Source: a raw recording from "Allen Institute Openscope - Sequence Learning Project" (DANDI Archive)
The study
Head-fixed mice on a running wheel passively watch three 2 s greyscale natural movie clips (A, B, C) while several visual cortical areas are imaged, to ask whether neurons come to predict a learned sequence and whether this is common to several areas.

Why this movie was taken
It is one of many recordings made before, during and after training, not chosen for what it shows. Awake male mouse 695164 (143 days; Cux2-CreERT2;Camk2a-tTA;Ai93) is 3 min into a training session, with two earlier ones on record. Two-photon imaging of primary visual cortex, 173 µm deep; GCaMP6f in upper-layer excitatory neurons brightens when a cell fires. Left: fluorescence. Right: the same field as dF/F against each pixel's median in this clip, black 0% to white +78%, so only increases show; flickering speckle is noise. 142 frames over 59.32 s (about 0.42 s apart), each averaging 4 raw frames; motion-corrected, cropped, shrunk and smoothed; pixels 1.2 µm. Clips run back to back in fixed order: C at 0.7 s, A 2.7, B 4.8, and so on, each clip returning about every 6 s. The mouse runs on and off (3 s means 0 to 41 cm/s; fastest 6-9 s, nearly still 0-3, 33-39 and from 57 s).

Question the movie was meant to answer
Which cells change in fluorescence, when, and does this relate to the clips or to running?

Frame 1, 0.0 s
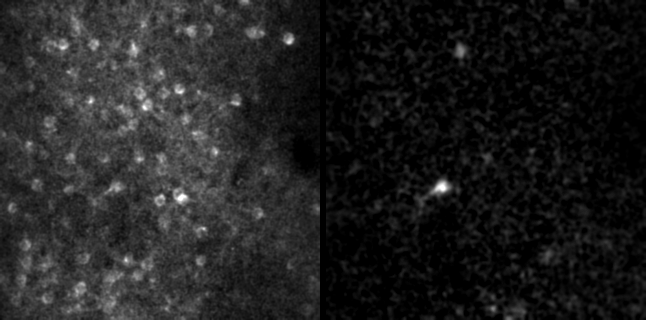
These are layer 2/3 excitatory neurons of primary visual cortex in an awake mouse, cells that combine thalamic and layer 4 visual input with local recurrent, feedback and neuromodulatory signals. Spikes open voltage-gated calcium channels; calcium binds GCaMP6f, which brightens quickly and fades over several hundred milliseconds, so each 0.42 s frame reports recent firing rather than single spikes. Many somata appear as rings because the indicator fills cytoplasm but is largely excluded from the nucleus, while the haze between them is neuropil, the mixed dendrites and axons of labelled cells. The dark patch at one edge is probably a blood vessel, which holds no indicator. Resting brightness also reflects expression, so a bright soma need not be active.

The experiment asks whether cells follow a particular clip, anticipate the next one, or follow running, which in other mouse V1 work often raises visual responses.

Now the mouse is nearly still and, from the fixed order, clip B is ending. Activity is sparse: one neuron is strongly elevated, its calcium signal extending into a tapering process, probably a proximal dendrite, and one soma is weakly raised, while most others sit near their medians. Firing probably began before the recording, so one frame cannot tie it to B.

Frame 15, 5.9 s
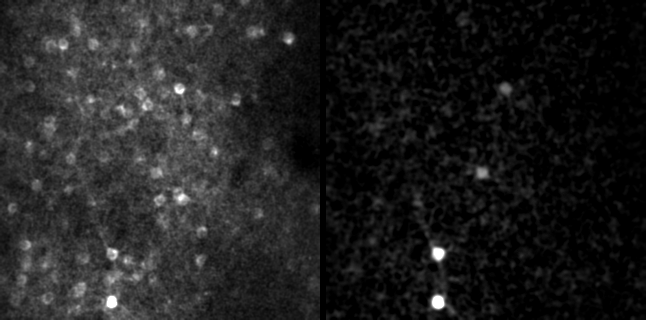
Firing passes between small, changing sets of neurons rather than raising the whole population. The cell active at the start is back near its median by 0.8 s, as calcium is cleared and GCaMP6f releases it. Midway through C another soma rises to about 60% at 1.7 s and has faded by 2.5 s. A third is bright at 2.9 s, just after A begins, and dim by 3.8 s. One neuron starts to rise at 5.5 s, and at 5.9 s, with B showing, it and a second reach at least the +78% ceiling, probably from bursts of spikes. A thin dendrite of one is also elevated, probably by back-propagating spikes opening its calcium channels. Two other somata rise less.

Both 0.0 and 5.9 s fall about 1.2 s into B, yet the first neuron stays quiet this time and the strong pair was quiet before. Neither pattern therefore repeated across these two presentations. The mouse was still then and is now close to its fastest running period, so running or arousal could contribute, but most neurons have not risen. Later B clips are needed to separate these explanations.

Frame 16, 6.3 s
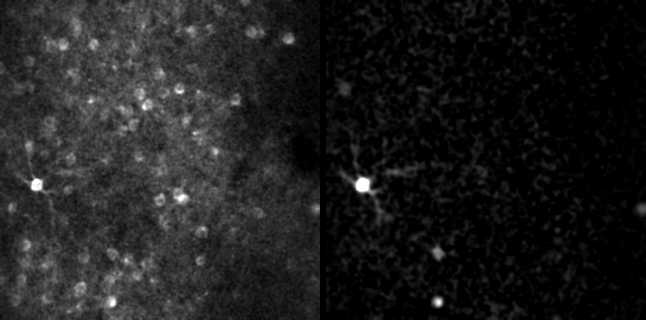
Firing passes to another neuron as the previous set falls silent. A soma that was only a dim ring at 5.9 s now exceeds the +78% ceiling, so it probably fired a burst within this 0.42 s step. Calcium also rises in several dendrites radiating from it, most likely because spikes back-propagate from the soma and open dendritic calcium channels, although local synaptic input could add to this. A separate elevated segment nearby may be another of its branches.

The earlier strong pair is fading, one cell faster than the other, as expected if firing stopped or slowed and calcium is being cleared. The two weaker somata are already near their medians, while one soma at the field's edge rises modestly.

The new burst comes about 1.5 s into B, just as fast running begins. Cells switching on and off together argues against a uniform running-driven increase, but one burst cannot separate a clip response from arousal or spontaneous firing.

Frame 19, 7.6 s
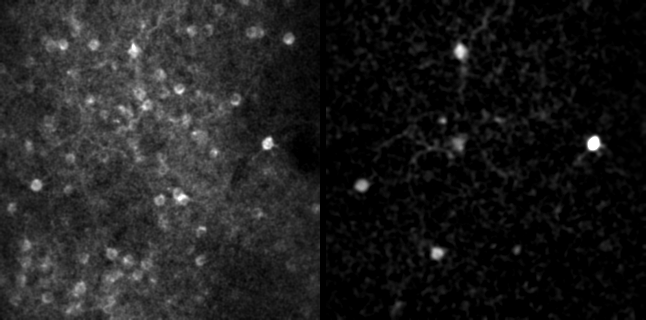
Firing keeps moving between individual neurons as C replaces B at about 6.8 s, during the fastest running. The strongly bursting neuron stays at the ceiling through 7.2 s, then falls by 7.6 s. Its dendritic signal fades before its soma, probably because thin processes clear calcium faster, though noise hides weak signals sooner there.

A second soma flashes at 6.7 s, in the last moments of B, with short raised processes, and keeps only about a fifth of its signal at 7.2 s. That fits one brief bout of spikes followed by ordinary GCaMP6f decay. About 0.4 s after C begins, a cell beside the vessel starts to climb and over two frames passes the ceiling, while another soma and its processes brighten at 7.6 s. One of the earlier strong pair has also risen again, so it was active in both B and C.

Fine branches become active at 7.2 s and are still raised at 7.6 s around a weakly raised, diffuse soma, probably the dendrites of a neuron lying partly outside the focal plane. Onsets stay staggered under sustained running, so running may permit firing but does not set its timing alone; C needs repeats.

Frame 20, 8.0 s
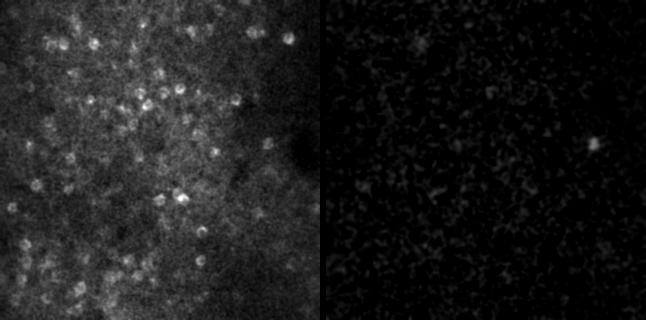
Nearly the whole active set goes quiet together, about 1.2 s into C and still in the fastest running. The neuron beside the vessel drops from the ceiling to a moderate signal, about a fifth of its peak, and its process fades. The other raised somata, including the returning member of the earlier pair, are near their medians, and the fine branches are lost in the noise.

Firing probably stopped or slowed in several of these cells at about the same time, perhaps because the part of C that drove them has passed, or through shared inhibition. The losses are steep but within what GCaMP6f does here: in this recording a soma typically keeps about a third of its peak one frame later, and less after the briefest events. The resting somata and the background keep their usual brightness and sharpness, so the quieting is a real fall in calcium rather than tissue moving out of focus during running.

No strong new burst replaces the set. Silence during the fastest running shows that running alone does not keep these neurons firing.

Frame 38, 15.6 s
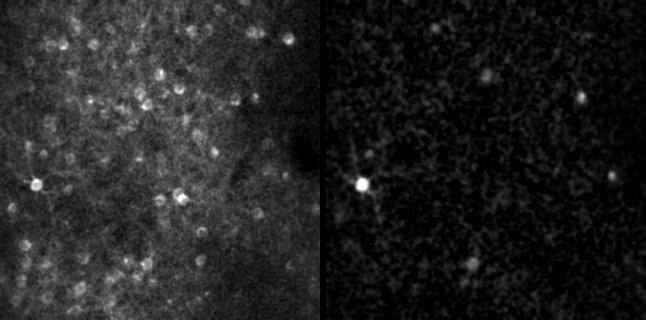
Layer 2/3 firing recovers from the quiet spell in ones and twos, and two cells seen earlier fire again. A soma brightens late in C at 8.4 s, and two others fire as A begins at 8.8 s, one with a process. A neuron with a short process follows at 9.3 s, and two neighbouring structures late in A at 10.5 s. At 11.8 s, in B, a weak segment appears where the neuron raised at 0.0 s lies, again about 1 s into B.

The strongest event before 15.6 s comes at 12.6 s, late in B: the soma that flashed at 6.7 s reaches the ceiling, with calcium in several dendrites, probably from back-propagating spikes. Both events fall in the last 0.3 s of B, a first hint that its firing follows that part of the clip. The soma active late in C at 8.4 s also rises faintly at 14.3 s, again late in C.

By 15.6 s, 0.8 s into A, the neuron that burst at 6.3 s in B is at the ceiling with raised dendrites. Several scattered somata rise less; shared visual drive or arousal could explain this coincidence. The neuron active at 9.3 s is quiet now, so it did not respond reliably to A.

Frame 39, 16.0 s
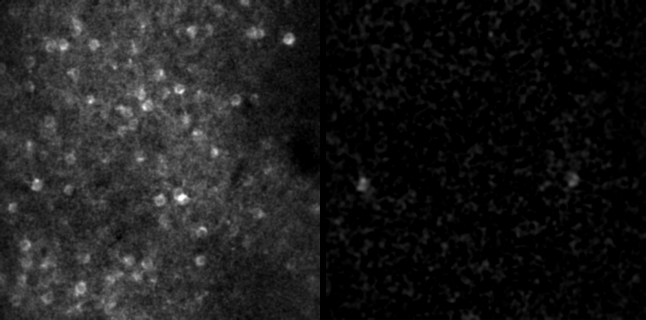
The newly active set fades within one step, about 1.2 s into A. The strongly bursting neuron falls from the ceiling to about a third of its peak and its dendrites drop into the noise, while the scattered somata that rose with it return to near their medians. Their firing probably stopped or slowed together, perhaps through loss of a common visual drive or through shared inhibition.

A one-frame loss of this size is ordinary GCaMP6f decay after a short burst. The background between cells was about 3% above its usual level at 15.6 s and is now back at that level, so the neuropil was probably part of the brief rise and is not being suppressed. The resting somata stay as sharp as usual, which argues against a focus change hiding activity.

Only one different soma, away from the burst cell, rises weakly, so no strong new set takes over. Because collective quieting has now occurred in A as well as C, it is not a response specific to C. The burst neuron also fired late in B at 6.3 s, so it is not selective for A.

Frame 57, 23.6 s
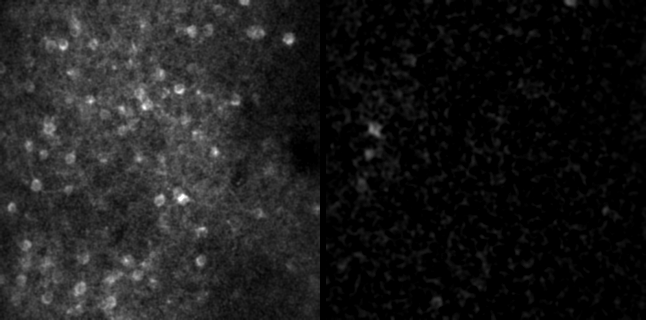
Firing peaks midway through B and then continues as short, staggered episodes. At 17.7 s, 0.9 s into B, two neurons rise strongly with several others, including the member of the 5.9 s pair that lies nearest the field's edge; that neuron has therefore fired again about 1 s into B. By 18.1 s three neurons are at the ceiling, and a fourth is raised with a fine dendritic arbour, probably filled by back-propagating spikes. All fade by 18.9 s. The neuron that fired at the very end of B at 6.7 and 12.6 s stays silent this time, so its response can fail.

Late in C, at 20.2 s, the fourth neuron rises again beside the soma that was active late in C at 8.4 s. Just after A begins at 20.8 s, another neuron lights up and by 21.5 s reaches the ceiling with calcium throughout its branching dendrites.

The field is nearly silent at 22.3 s, late in A, where activity was also low at 10.1 and 16.4 s, so weak drive from this part of A is possible. Now, 0.8 s into B, neighbouring somata and the neuropil around them rise moderately, perhaps through shared local input.

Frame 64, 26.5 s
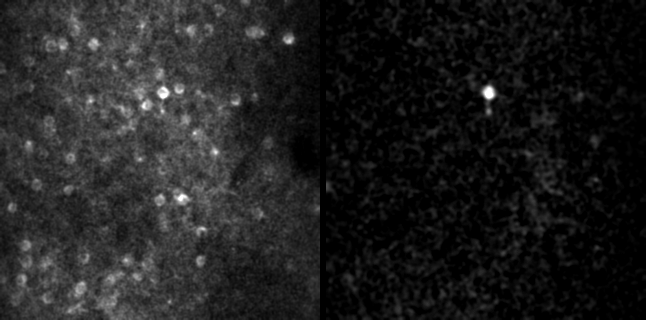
Firing speeds up into a relay of brief bursts as B gives way to C at 24.8 s, and much of the relay repeats earlier timing. At 24.0 s, 1.2 s into B, the neuron that burst at 6.3 and 15.6 s rises. At 24.4 s the late-B neuron of 6.7 and 12.6 s follows with several dendrites, and it is at the ceiling just as C begins.

At 25.2 s, 0.4 s into C, fine branches light up in much the same pattern as at 7.2-7.6 s, the same delay after C onset. They are probably the arbour of one neuron mostly outside the focal plane, and not of the soma brightening beside them. By 25.7 s that soma and two others reach the ceiling, one with raised dendrites. One of the trio is the cell beside the vessel, in the same place and at nearly the same phase of C as at 7.6 s.

The trio falls together by 26.1 s at a rate ordinary for GCaMP6f after brief firing. Another neuron then reaches the ceiling at 26.5 s, 1.7 s into C; it is the soma raised late in C at 8.4 and 20.2 s. Different neurons thus seem tied to different moments of the clips.

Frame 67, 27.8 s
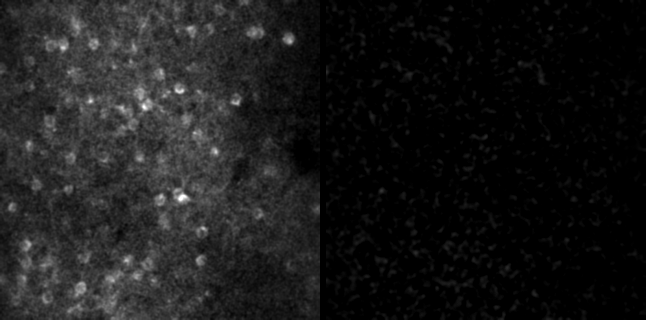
Layer 2/3 firing runs down into one of the quietest states so far as C ends and A begins at 26.8 s. The late-C neuron that was at the ceiling falls to about a tenth of its peak by 26.9 s, along with the signal just beside it, probably a proximal dendrite. Its spiking has probably stopped, and resting somata keep their brightness, so the fall is one of calcium and not of focus.

Several scattered structures, including one soma, rise only weakly at 26.9 s and are almost gone by 27.3 s, so the relay fades without a new burst. By 27.8 s no soma stands out, and the background between cells is slightly lower too, about 2% below its usual level, consistent with quieter neuropil.

This is about 1.0 s into A, just past the phase of the strong burst at 15.6 s, yet that neuron stayed silent at 27.3 and 27.8 s. Any response of that neuron to early A is therefore unreliable. The mouse is running at nearly 30 cm/s, so running does not prevent this lull either.

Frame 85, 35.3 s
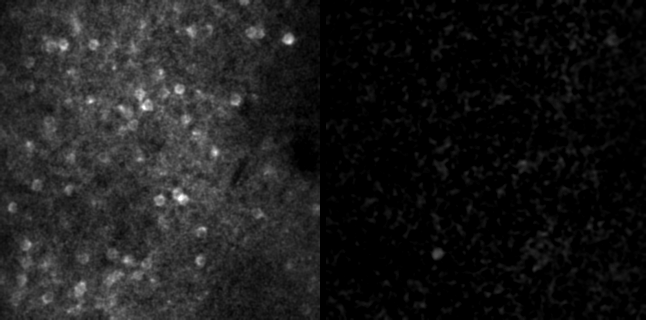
After a quiet A, layer 2/3 neurons fire in a short sequence through B, then fall quiet as the mouse slows. At 29.4 s, 0.6 s into B, a neuron brightens together with its radiating dendrites. At 29.9 s the cell nearest the field's edge in the 5.9 s pair reaches the ceiling about 1.1 s into B, as it did then. At 30.7 s, in the last 0.2 s of B, the late-B neuron of 6.7, 12.6 and 24.8 s bursts with calcium filling long dendrites, probably by back-propagating spikes. The same neurons are thus returning at their own moments of B, as expected if features of the clip drive them.

None stays clearly raised at 31.6 s, 0.8 s into C. At 32.4-32.8 s, as C gives way to A, several scattered somata rise weakly, along with patches of neuropil, just before the mouse becomes nearly still; broader shared input or an arousal change could explain this. From 33.2 to 34.1 s activity is minimal, another lull in A.

Now, 0.5 s into B, one soma is modestly raised with the mouse nearly still, so its firing does not require running. It was also raised in C at 7.6 and 31.6 s, arguing against exclusive tuning to one clip.

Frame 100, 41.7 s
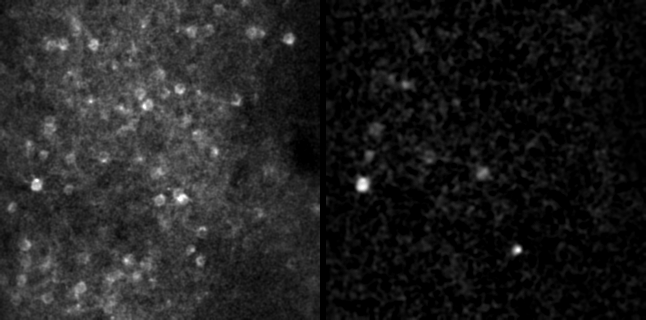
Firing stays sparse while the mouse is nearly still, but a single neuron can still burst strongly. At 36.2 s, 1.4 s into B, a soma reaches the ceiling with a faint process; it is a neuron that burst at 18.1 s, 1.3 s into B, so it repeats its phase and does not require running. The edge-side neuron of the 5.9 s pair and the late-B neuron both stay silent in this B, as in the still period at the start. Reduced drive during stillness could explain that, as locomotion raises V1 excitatory responses to visual stimuli elsewhere (PMC5030095), but two still periods are few.

The field is almost silent through C, which begins at 36.8 s, and only one soma near the field's edge rises moderately in A, at 39.5 s. Late A is quiet again at 40.4 s with the mouse moving, so stillness alone does not explain that recurrence.

At 41.2 s, 0.4 s into B, the neuron that burst at 6.3 s reaches the ceiling with raised dendrites. By 41.7 s its dendrites have faded and its soma has dipped slightly, while a separate soma rises strongly and several others weakly, perhaps through shared visual drive or renewed arousal.

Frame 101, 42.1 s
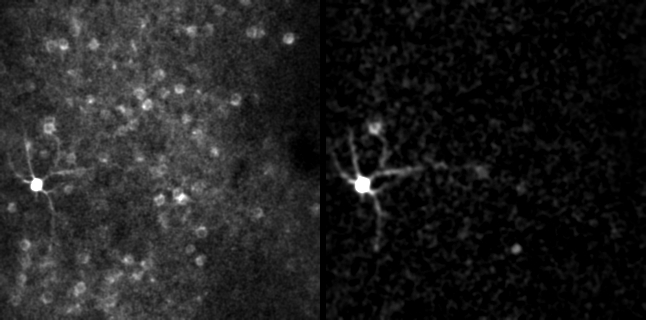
One layer 2/3 neuron escalates into an intense burst about 1.3 s into B. Its soma has been strongly raised since 41.2 s and had lost its dendritic signal at 41.7 s; now it far exceeds its earlier brightness, and calcium fills several dendrites that stand out even in raw fluorescence. These are existing branches, probably mostly basal dendrites lying in the imaging plane. Back-propagating spikes probably open calcium channels along them, perhaps aided by synaptic input. A focus shift could not easily produce so large a rise across soma and connected branches.

This is the neuron that burst 1.5 s into B at 6.3 s and rose 1.2 s into B at 24.0 s. It skipped other B clips and fired in A at 15.6 s, so it is drawn to this part of B but neither reliably nor exclusively.

A nearby soma also strengthens, its nucleus sparing fitting cytoplasmic calcium; it is the neuron that burst with its dendrites in B at 29.4-29.9 s. The curved process between the two could belong to either cell, so it does not show a connection. Meanwhile the other strong soma fades and most weak ones return toward their medians, so recruitment is selective.

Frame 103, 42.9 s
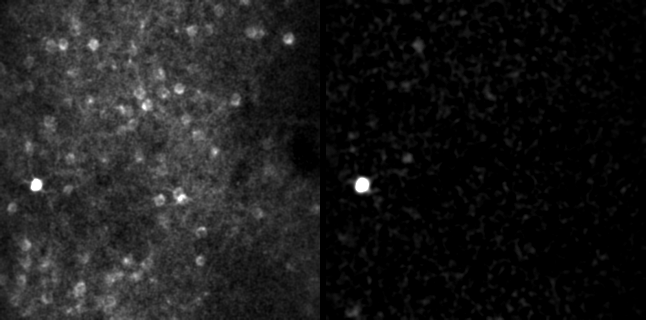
The bursting neuron's calcium signal withdraws into its soma as B gives way to C at 42.8 s. At 42.5 s the outer parts of its dendrites are already lost and only stretches near the soma remain; by 42.9 s little more than stubs are left, while the soma is still far above the +78% ceiling. Back-propagating spikes have probably become fewer or stopped. Thin dendrites, with more membrane per volume, probably clear calcium faster, whereas the soma started from a much larger load. Because the soma is off the scale, some continued firing cannot be excluded.

The nearby soma and the curved process fade together by 42.5 s, so that cell's episode was shorter. One distant soma brightens at 42.5 s and is largely gone at 42.9 s. It is the late-B neuron of 6.7, 12.6, 24.8 and 30.7 s, and it fires, more weakly this time, 1.7 s into B. Its return after silence in the last, nearly still B supports a clip-timed response whose strength varies. The rest of the population stays near its medians, so even the intense burst recruits no visible lasting activity around it.

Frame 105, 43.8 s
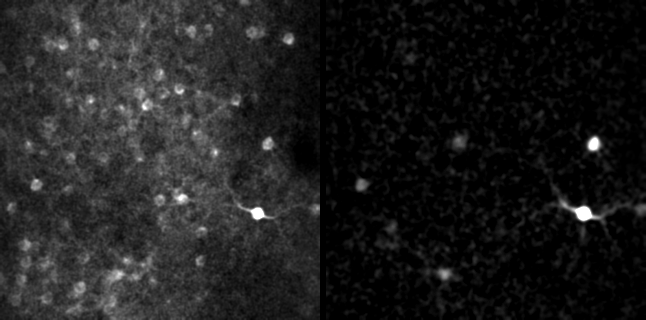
Early C recruits a partly familiar set of neurons. The neuron that burst in B dims over both steps to a weak somatic signal, so its spiking has probably slowed. At 43.3 s, 0.5 s into C, a spray of fine branches lights up around a diffuse, weakly raised soma, in the pattern seen at 7.2-7.6 and 25.2 s. All three episodes fall 0.4-0.8 s into C, so one neuron mostly outside the focal plane probably responds to the start of this clip. By 43.8 s the branches are lost while that soma stays weakly raised. Another neuron goes from a faint ring to far above the ceiling in one step, its existing dendrites filled with calcium, probably by back-propagating spikes.

The soma beside the vessel rises at 43.3 s and passes the ceiling at 43.8 s. It is the neuron active early in C at 7.6 and 25.7 s, lying in the same place each time, so an early-C response is likely, though it skipped several C presentations. It was at its median 0.1 s into C at 42.9 s and also before C on the other two occasions, so it follows the clip onset and shows no anticipation.

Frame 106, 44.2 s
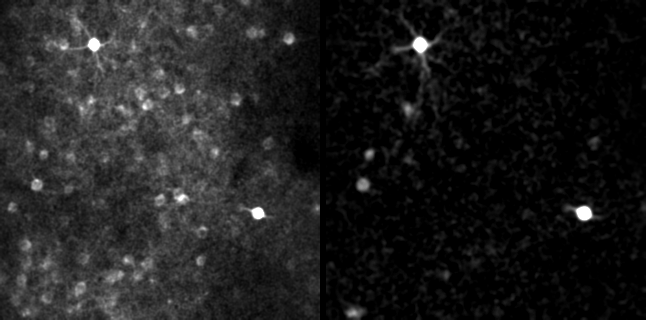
Strong firing spreads to another, distant neuron about 1.4 s into C. Its soma goes from an unremarkable ring near its median to far above the +78% ceiling in one step, and calcium fills several existing dendrites radiating from it, probably through back-propagating spikes. This is the neuron that has fired at the end of B in most presentations, most recently and weakly at 42.5 s. A second, larger burst about 1.7 s later, well inside C, shows that its firing is biased to late B and not confined to it. A weakly raised spot beside one descending branch could be part of this arbour or a separate cell.

The neuron that burst at 43.8 s keeps a saturated soma, but its dendrites shrink to stubs. That repeats the dendrite-first decay seen at 42.5-42.9 s, so its spiking has probably slowed or stopped.

The soma beside the vessel drops from the ceiling to a faint signal, a normal one-step decay after brief firing. It had also faded by 1.2-1.3 s into C at 8.0 and 26.1 s, which fits a short early-C response. A few other somata rise weakly or persist, including the neuron that burst at 42.1 s, so recruitment remains selective.

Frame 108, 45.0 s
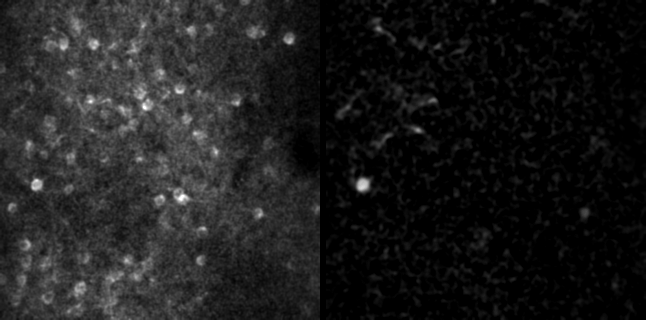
The two strong bursts run down as C gives way to A at 44.8 s. Both neurons lose their dendritic signal by 44.6 s while their somata stay near the ceiling, the same dendrite-first decay as before. By 45.0 s the late-B neuron is back to an ordinary ring near its median and the other is only weakly raised, so spiking has probably stopped in both. The spot beside the descending branch outlasted that arbour at 44.6 s, which favours a separate cell.

One soma behaves differently: it is the neuron that burst at 42.1 s. It never returned to its median, staying about 35-45% up through C, and at 45.0 s, just after A begins, it strengthens to about 64%. Continued or renewed firing must replace the calcium being cleared over these seconds, which makes it unlike the brief bursts elsewhere.

Several short branches also light up in one step around a patch with no clearly raised soma. They may be dendrites of a neuron outside the focal plane, invaded by its spikes. Resting somata keep their usual brightness and sharpness in this step, so the branches and the decay reflect calcium more than a change of depth.

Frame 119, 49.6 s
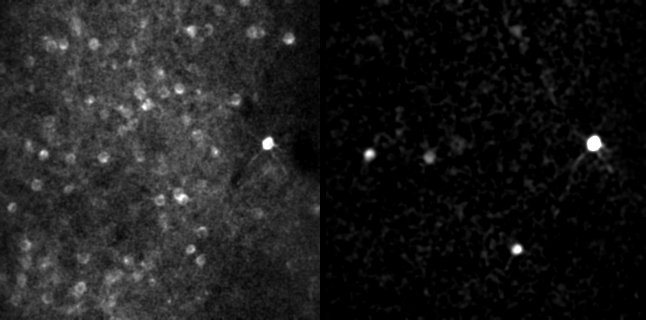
Strong firing passes between neurons, most of them repeating earlier timing. The neuron raised since 41.2 s bursts again at 45.9 s, 1.1 s into A, with calcium in its dendrites. It also burst in A at 15.6 s, so it can respond in both A and B, but because it was already raised, A need not have started this episode. By 46.7 s, late in A, its arbour is silent and the field is quiet once more.

B then recruits a sequence. A neuron active in B at 18.1 s rises at 47.5 s. At 48.0 s, 1.2 s into B, the edge-side neuron of the 5.9 s pair and the neuron that burst at 18.1 and 36.2 s are strong. At 48.8 s the late-B neuron reaches the ceiling at the changeover, and it has quieted by 49.2 s.

At 49.6 s, 0.8 s into C, the neuron beside the vessel lights up intensely, to about three times its resting brightness, with several dendrites, alongside two separate bright somata. It was at its median as C began and only slightly raised at 49.2 s. This is its fourth early-C episode, so the response looks clip-linked but intermittent, and it follows C onset.

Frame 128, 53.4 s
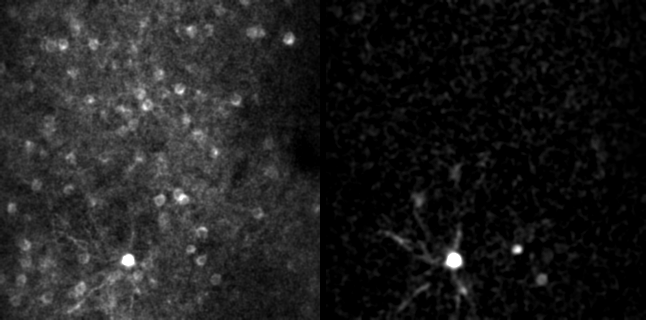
Layer 2/3 firing runs through a familiar late-C response, falls silent through A, then returns with one intense burst in B. By 50.5 s, 1.7 s into C, the neuron beside the vessel is only a weak ring and its dendrites are lost, again fitting a brief, early-C episode. The neuron now at the ceiling is the one active late in C at 8.4, 20.2 and 26.5 s. It too is quiet by 50.9 s, as A begins, when only faint somata and a process remain.

From 51.3 to 53.0 s almost nothing is raised and the background is about 2% low, while resting somata stay sharp, so the lull is real. It fills A and ends with B, the mouse is still moving, and most A clips so far have had a quiet second half, so A probably drives few of these neurons.

At 53.4 s, 0.6 s into B, a neuron jumps far above the ceiling, with calcium in dendrites all around its soma, probably from back-propagating spikes. It also fired 0.7-1.3 s into B at 17.7-18.1 and 47.5 s, so it repeats within B, though it skips most presentations. A smaller nearby cell, also active in C at 49.6 s, rises with it and so is not exclusive to C.

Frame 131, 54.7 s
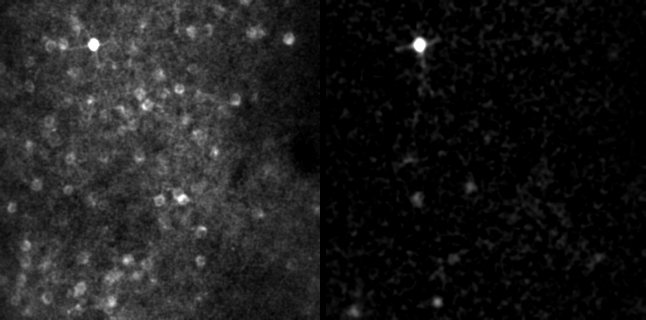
Firing hands over between several neurons within B, in an order seen before. The 53.4 s burster loses its dendritic signal by 53.9 s while its soma stays saturated, then fades to moderate and nearly to its median, again dendrites first. Its smaller companion fades sooner.

At 53.9 s, 1.1 s into B, two other neurons are strongly raised, each with a short process. One is the edge-side neuron of the 5.9 s pair, which has now risen clearly near this phase of B at 5.9, 17.7, 29.9, 48.0 and 53.9 s. The other, slightly raised at 53.4 s and still bright at 54.3 s, burst at the same phase at 18.1, 36.2 and 48.0 s. Both are only weakly raised by 54.7 s.

At 54.7 s, 1.9 s into B, the late-B neuron jumps far above the ceiling with calcium in its proximal dendrites, as it did at the end of B at 6.7, 12.6, 24.8, 30.7 and 48.8 s. The same cells returning in the same order is what features of the clip would produce: each neuron is driven briefly when its preferred content passes through its receptive field. Sparse, precisely timed episodes like these are known in mouse V1 during other natural movies (PMC8397750).

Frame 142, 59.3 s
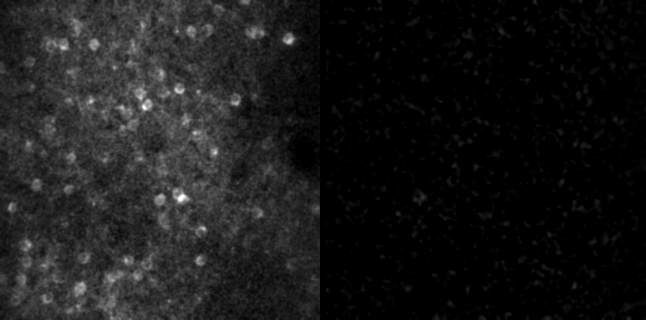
Layer 2/3 firing shrinks to one last strong burst, then gives way to near silence. The late-B neuron is close to its median by 55.5 s, when only a different soma is moderately raised. At 56.0 s, 1.2 s into C, the late-C neuron of 8.4, 20.2, 26.5 and 50.5 s passes the ceiling; it peaks at 56.4 s with short stubs of raised dendrite, probably from back-propagating spikes, and by 57.2 s its calcium has largely cleared.

No soma is clearly raised from then through A and into the first 0.5 s of B, and the background is 1-3% low, while resting somata stay visible, so a focus shift is unlikely to explain the silence. The mouse becomes nearly still here, so lower arousal may contribute, but the lull also fits the quiet that A brings in other cycles.

No clear rise appears beside the vessel throughout this C, so that neuron's early-C response stays intermittent. Overall, sparse bursts dominate, and several return at fixed moments of B or C across cycles. The clips therefore set much of the timing, while which neurons answer on a given pass still varies.

